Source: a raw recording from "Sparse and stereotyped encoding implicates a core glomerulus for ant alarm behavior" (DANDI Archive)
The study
The authors image odour-evoked calcium responses in the antennal lobe, the brain's first smell centre, of living clonal raider ants (Ooceraea biroi). They give alarm pheromones, general odorants or paraffin oil (negative control), and ask how alarm pheromones are represented across glomeruli and how alike this is between individuals.

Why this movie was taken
It is one of many recordings in the unilateral alarm pheromone set; nobody chose it for what it shows, so it may be uneventful. A worker 97-104 days into adulthood (ObirOrco-QF2, 15xQUAS-GCaMP6s, ie1-DsRed) received 3% 4-methyl-3-hexanol, an ant alarm pheromone, from 2.3 to 7.3 s. GCaMP6s in olfactory sensory neuron axons brightens as calcium rises. Right antennal lobe, two-photon; up is lateral, right is anterior, though the picture may be rotated or mirrored. Left: fluorescence, dim planes brightened, fixed contrast. Right: largest dF/F among planes against the first two volumes, black 0% or less, white +344%; falls are not shown, and movement or depth drift can cause speckle, patches or bright edges. Maximum projection of 8 of 33 planes (35-140 µm deep, 15 µm apart), so depth is lost; sideways movement cancelled per plane. 40 volumes, about 1.2 s apart, 0-47.18 s; 0.385 µm per pixel.

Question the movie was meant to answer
Does fluorescence in the antennal lobe change around the odour, and if so where, when and for how long?

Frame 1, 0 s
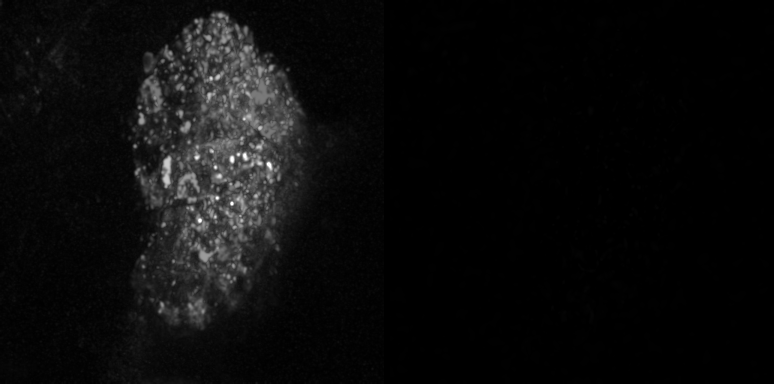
The sensory axons of the right antennal lobe are at rest, waiting for odour. Each olfactory sensory neuron in the antenna typically expresses one tuned odorant receptor with the co-receptor Orco, which together form an odour-gated cation channel. Neurons sharing a receptor send their axons to the same glomerulus, a ball of synapses with projection neurons and local interneurons; clonal raider ants have about 500. Here only the Orco-expressing sensory axons carry GCaMP6s, so the movie reports their input, not the output of the lobe.

When odour opens the receptors, the neurons fire, calcium enters their terminals and GCaMP6s brightens. The experiment asks which glomeruli 4-methyl-3-hexanol recruits, few or many, and whether their calcium outlasts the five-second pulse.

Baseline GCaMP6s already outlines an elongated lobe packed with axon terminals, with denser patches that are probably glomeruli and many small bright spots that may be swollen terminals or indicator aggregates. Resting brightness mixes expression level with calcium, so bright spots need not be active neurons. The near-black dF/F map is expected, because this volume helps define the baseline; it cannot by itself rule out steady spontaneous firing.

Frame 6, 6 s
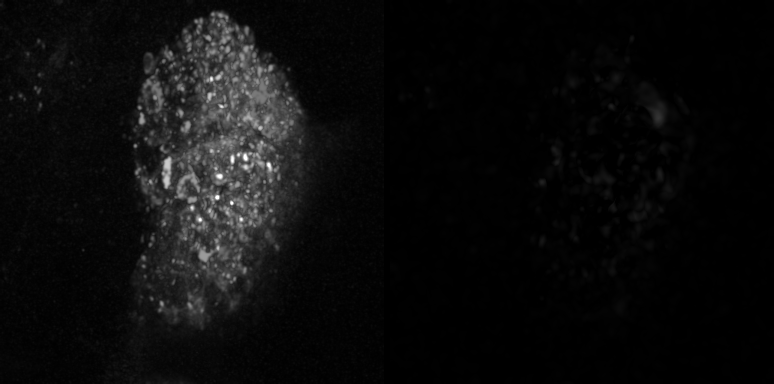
Alarm pheromone has nominally been flowing for nearly four seconds, yet most of the lobe's sensory input shows no clear rise in calcium; delivery through the tubing may mean that odour is only now reaching the antenna. The best candidate response is local: by 6 s a compact, smooth dF/F patch, about 9 by 5 µm, has appeared at the anterolateral edge, roughly the size expected for one or a few glomeruli. If real, axons sharing a receptor sensitive to 4-methyl-3-hexanol are probably firing together and loading their terminals with calcium. One volume cannot establish that, so the test is whether the patch persists and then decays once the odour has gone.

The scattered flecks and posterior-edge spots at 4-5 s look less like firing: fine bright structures changed together in the raw fluorescence and partly reverted by 6 s, as a brief depth shift would produce. Such a shift may hide weak responses, and since it precedes the local patch, the movie gives no sign that odour triggered it.

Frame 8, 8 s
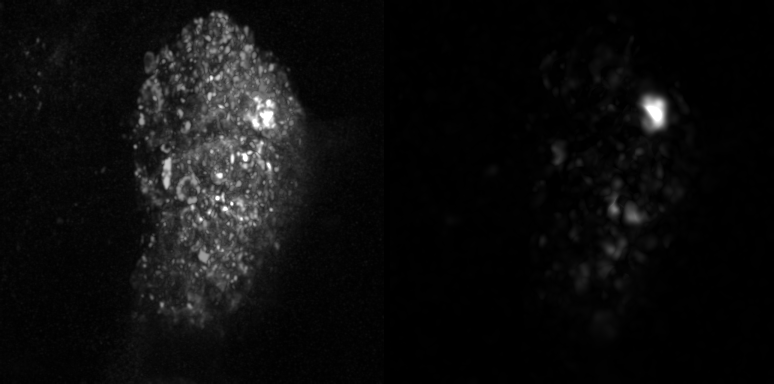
The sensory axons now answer the alarm pheromone strongly in one small part of the lobe. The anterolateral patch, barely visible at 6 s, climbs steeply through 7 s and reaches the top of the dF/F scale by 8 s. Raw fluorescence brightens there while neighbouring structures hold their places, so calcium entry explains this far better than drift. Its lobed outline suggests one or a few adjoining glomeruli, though the projection merges depths.

Weaker, smooth patches build up in the central and medial lobe, probably glomeruli whose receptors bind the odour less well. A posterior-edge patch also appears but stops growing by 8 s; movement remains possible there. Most of the lobe stays quiet, so the input is sparse.

Calcium is still rising just after the nominal odour offset. Common GCaMPs rise within about 0.1 s of firing (PMC10060165), so the indicator cannot explain a lag of more than three seconds. The odour probably reached the antenna late, which would put its departure late too.

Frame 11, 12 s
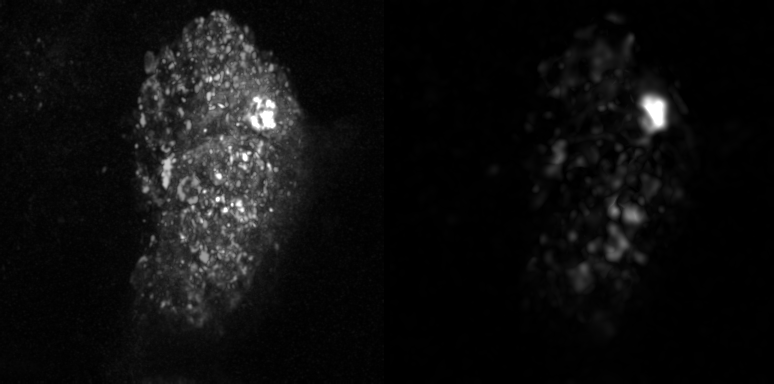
The strongly driven axons at the anterolateral edge keep their terminals loaded with calcium almost five seconds after the nominal odour offset. The saturated core fills out by 10 s and then holds its size, about 13 by 9 µm, through 12 s, although the clipped scale could hide a peak or slow decline. If odour arrived three to four seconds late, as the 6 s onset suggests, a five-second pulse would have left the antenna only at about 11 s, so most of this plateau may simply be odour still present. A dimmer lobe on its posteromedial side rises together with it and stays distinct, perhaps a second, weaker glomerulus.

The central and medial patches keep their positions and mostly strengthen; the central one levels off near 10 s with the strong patch, while the medial ones are still growing. By 11-12 s a faint dF/F increase also spreads through the lateral and central lobe. That could be broad weak activation, but ring-like structures fade and the elongated posterior structure changes shape in raw fluorescence, so depth drift probably contributes to this late growth, and makes the posterior-edge patch especially doubtful.

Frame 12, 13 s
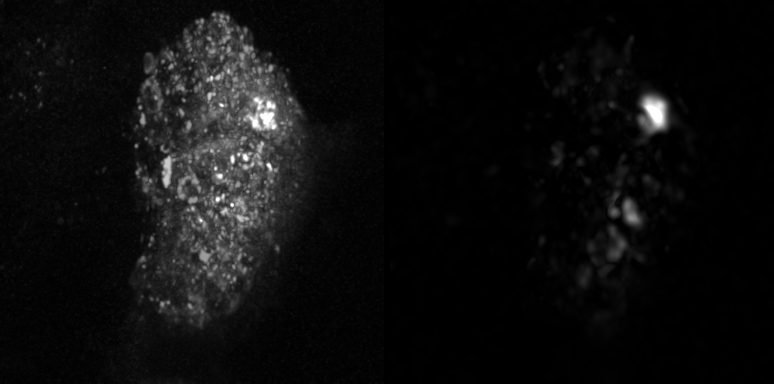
The strongly driven axons at the anterolateral edge still hold high calcium nearly six seconds after the nominal odour offset, but the first hint of decline may be showing. The saturated core of the patch shrinks by almost half from 12 to 13 s while its outline stays put, as expected if odour has now left the antenna and calcium is starting to clear from the terminals. One step is not enough to call it decay, because the tissue also shifted.

That shift helps sort the weaker signals. The faint dF/F increase across the lateral and central lobe mostly drops away within one volume, just as ring-like structures at the posterolateral edge reappear in raw fluorescence and the elongated posterior structure regains its earlier shape. The broad rise and much of the posterior-edge patch were therefore probably depth drift, not widespread weak input. The main central patch keeps its full strength through the shift, though it changes shape, which strengthens the case that it is a real, weaker glomerular response. Its smaller neighbour and the medial patches lose about a third to more than half of their signal at once, so part of their earlier growth was probably drift too, even though a smooth remainder survives in place.

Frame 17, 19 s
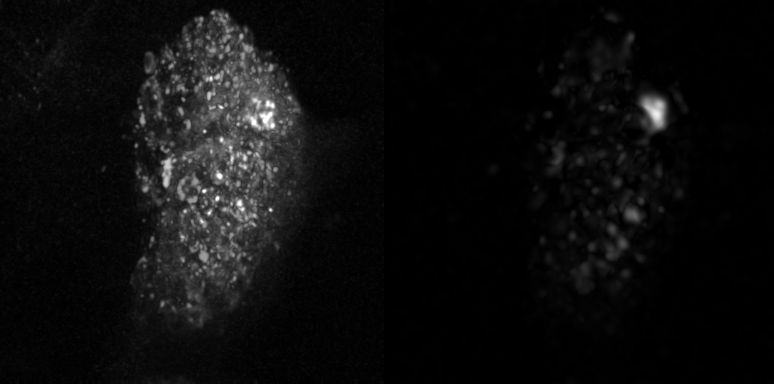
The alarm-pheromone response is now decaying, slowly, so the hint of decline at 13 s was real. The anterolateral axons lose calcium step by step: the saturated core shrinks through 18 s and by 19 s no part of the patch reaches the top of the scale, while its position does not change. The terminals still hold strong calcium, about 230% above rest, almost 12 s after nominal odour offset. Even allowing for a late-arriving pulse, that is longer than GCaMP6s decay alone should last, so residual odour, continued firing or slow calcium clearance probably contributes.

The weaker inputs fade too. The dimmer posteromedial lobe of the patch loses nearly half of its signal, and the central patch about a third. Falling odour could release less sensitive receptors first, but clipping hid the strong patch's early decline, so their rates cannot be fairly compared.

The faint speckle spreading through the lobe at 18-19 s, including the posterior edge, is probably renewed depth drift, since fine raw structures change with it and it runs against the fading response.

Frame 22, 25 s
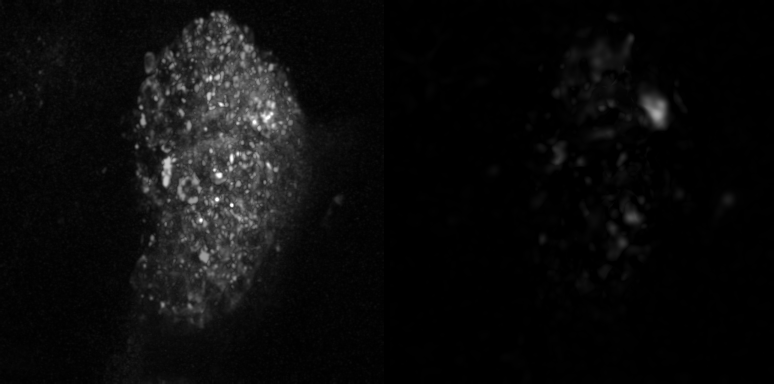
The strongly driven axons at the anterolateral edge keep clearing calcium, and nothing suggests a second burst of input. Their patch loses a little over a third of its dF/F from 19 to 25 s without moving, yet it is still the strongest signal in the lobe about 18 s after nominal odour offset. Such a slow, smooth fall suggests that drive to these terminals tapers off, perhaps as residual odour leaves the antenna, or that calcium clears slowly. Sensory axons alone cannot separate these.

The central patch dims by about the same proportion but stays recognisable, so its weaker input is also long-lasting and, now that neither site is clipped, fades no faster than the strong one. The surrounding speckle persists to 23 s, then mostly disappears by 25 s as several bright raw spots fade and the ring-like structure beside the elongated posterior one becomes clearer. That supports depth drift rather than late recruitment of many glomeruli.

A faint body appears abruptly beyond the anterior edge at 23 s and then stays in place. It lies outside the glomerular tissue, so it is probably something that moved into view, not odour input.

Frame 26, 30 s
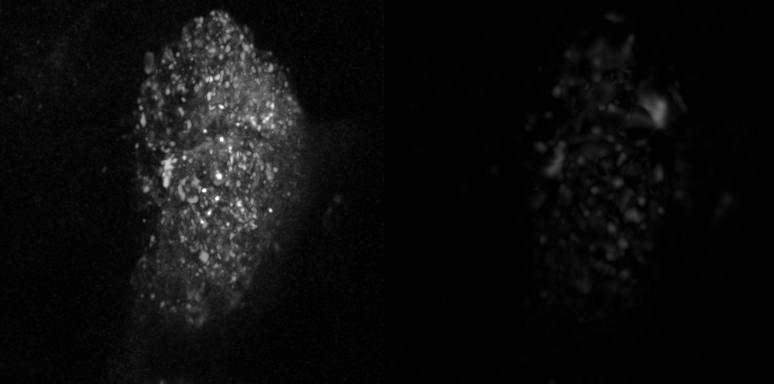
The strongly driven anterolateral axons are still slowly clearing calcium. Their patch loses another third of its dF/F between 25 and 30 s in the same place, yet it remains the strongest signal in the lobe nearly 23 s after nominal odour offset. With no rebound, this still looks like one long, fading response rather than renewed firing. The central patch also fades, and by 30 s it barely stands out from the spots around it, so that weaker input is close to undetectable here.

Speckle returns across the lobe from 27 s, probably through depth drift rather than late odour input: many small structures brighten together while the true responses fade, and the elongated posterior structure changes shape in raw fluorescence. A thin, sharp-edged arc also stands out on the posteromedial side of the strong patch. It comes with this drift and does not fade with the response, so it is more likely a displaced tissue edge than further input. It should not be confused with the dimmer lobe on that side, which had risen and fallen together with the strong patch and was already near background by 25 s.

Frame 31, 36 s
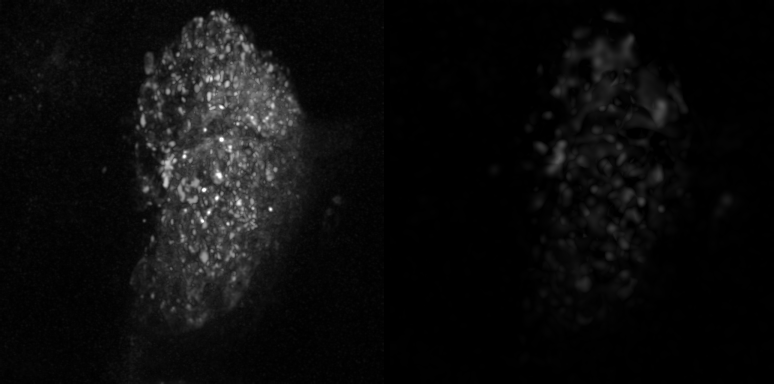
The strongly driven anterolateral axons have now lost most of their odour-evoked calcium. Their patch dims in place from 30 to 36 s, faster after 33 s, until it is only about as bright as the doubtful posterior-edge patch. It is still recognisable nearly 29 s after nominal odour offset, so the terminals are probably close to, but not fully back at, rest.

The faster last part should not be read as quicker calcium clearance. Over the same seconds the elongated posterior structure changes shape in raw fluorescence and a faint haze spreads on the lateral side of the patch, so depth drift may be carrying part of the glomerulus out of the sampled planes.

Speckle persists and slightly strengthens across the lobe without any common onset, and the sharp arc beside the patch remains while the patch fades. Both fit a slow depth offset from baseline better than late odour input. The central response can no longer be told from this background.

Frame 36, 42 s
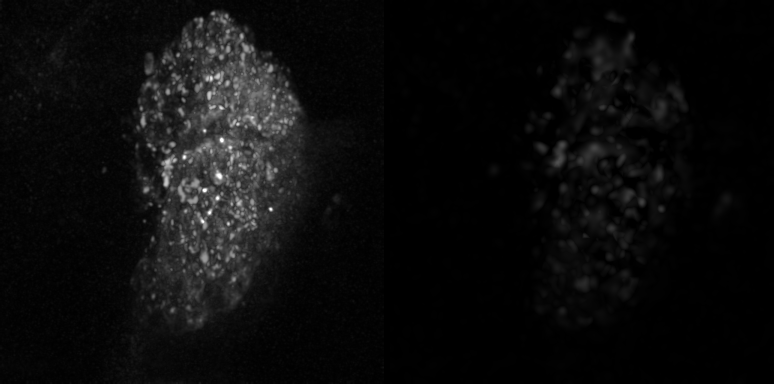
The strongly driven anterolateral axons have almost returned to rest. Their patch keeps dimming in place from 36 to 42 s and ends close to the level of the surrounding speckle, nearly 35 s after nominal odour offset. The bright raw structures mostly hold their positions meanwhile, so continued calcium clearance is probably the main cause. Because the sharp arc and posterior-edge patch persist, a depth offset from baseline remains, and the exact end of the response cannot be timed.

One small signal runs against this decline. A smooth, weak patch emerges between the posterior edge and the lobe centre at 40 s and strengthens through 42 s, while most neighbouring spots stay steady. Axons of one glomerulus may be firing spontaneously or meeting a trace of odour, but local depth drift could also bring brighter tissue into the planes. So late an onset makes a direct response to the pulse unlikely; the last volumes should show whether it lasts.

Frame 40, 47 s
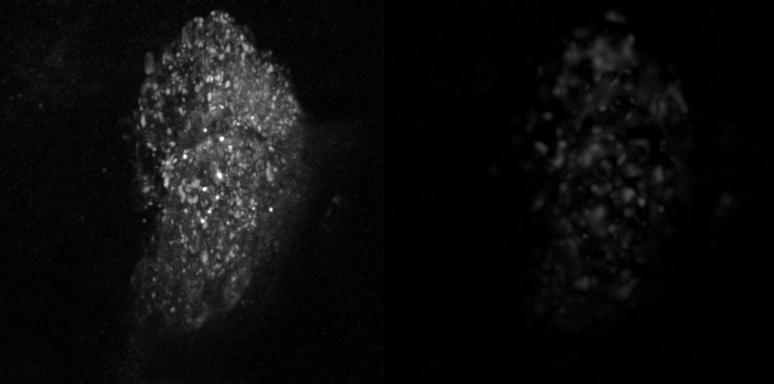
The strongly driven anterolateral axons are now at or near rest. What remains at their site is no brighter than other parts of the lobe and has broken into thin streaks beside the sharp arc, more like displaced edges than a filled glomerulus, so any remaining calcium signal cannot be separated from drift.

The late patch between the posterior edge and lobe centre lasts, strongest at 46 s and slightly dimmer at 47 s. It is no longer a lone exception: smooth patches at the lateral tip and medial to the centre also strengthen, while a dark gap widens just medial to the old response and posterior raw structures blur. Gains beside losses favour depth drift, making my suggestion of spontaneous firing or trace odour less likely.

Overall, the clearest input is one or a few anterolateral glomeruli, rising from about 6 s, declining from about 13 s, halving roughly every 9 s once off the clipped scale and gone into background by the end, with weaker central and medial responses. The cause of this persistence remains unresolved.

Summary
Olfactory sensory neurons carry odour information from the antenna into the antennal lobe, where axons sharing a receptor typically converge on one glomerulus. GCaMP6s reports calcium in these input axons only. At 0 s they show resting fluorescence. A compact anterolateral patch appears by about 6 s, during the nominal 4-methyl-3-hexanol pulse, and saturates the dF/F scale by 8 s; odour probably reached the antenna three to four seconds late. One or a few adjoining glomeruli are probably receiving strong input. Weaker central and medial patches build from about 7-8 s and are clear at 12 s, while most of the lobe shows no convincing response. The strong patch plateaus through about 12 s, declines from 13 s, and dims in place until it cannot be separated from background by 47 s. The central patch fades at a similar rate but, starting lower, reaches background by about 30-36 s. Widespread speckle, the posterior-edge patch and most late patches probably reflect depth drift, because fine raw structures change with them and gains occur beside losses.

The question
Yes, fluorescence changes around the odour, and the movie answers partly: clearly for the main site, less so for weak inputs and exact duration. The anterolateral response is absent at 0 s, visible by 6 s, strong in both raw fluorescence and dF/F at 8-12 s, still about 230% above rest at 19 s and under 60% at 36 s. It therefore lasts roughly 30-35 s, far beyond the nominal five-second pulse. Central and medial changes at 8-19 s are weaker but probably real: a second 3% 4-methyl-3-hexanol recording of the same ant shows the same anterolateral, central and medial sites with a similar time course, and no comparable posterior-edge patch at 8-13 s. In the same ant, 4-methyl-3-heptanone raises the central site but leaves the anterolateral one near background, so that response is not a general effect of air flow or movement. Clipping hides the peak, drift obscures the end, and projection prevents counting glomeruli. No paraffin oil recording was available for comparison.

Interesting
1. The strong input outlasts the pulse by tens of seconds, with a decay time constant near 13 s between 19 and 36 s. Lingering odour, continued firing or slow calcium clearance could explain this. I am confident of the persistence, not its cause. Measuring odour at the antenna while recording sensory neuron spikes, and varying pulse length, would separate them.

2. The central patch is weaker than the anterolateral one but does not decay faster: after 19 s, when neither is clipped, its time constant is about 15 s. Its earlier disappearance therefore mostly reflects a smaller starting signal, not earlier release of a less sensitive receptor. A small neighbour of the central patch falls faster, but drift affects it. A shared decay would fit odour leaving the antenna slowly, though common clearance kinetics would look alike. A concentration series at lower gain, analysed plane by plane, would test this.

3. The anterolateral site answers this alcohol but hardly the ketone in the same ant. Other work on this species describes a "panic glomerulus, alcohol" that does not respond to 4-methyl-3-heptanone (PMC11265976). That this site is that glomerulus is my guess. At 12 s its raw signal, about 13 by 9 µm, consists of several bright clumps separated by darker gaps, which could be neighbouring glomeruli or clusters of terminals within one. Finer depth sampling, then synaptic staining of the same lobe, could decide.

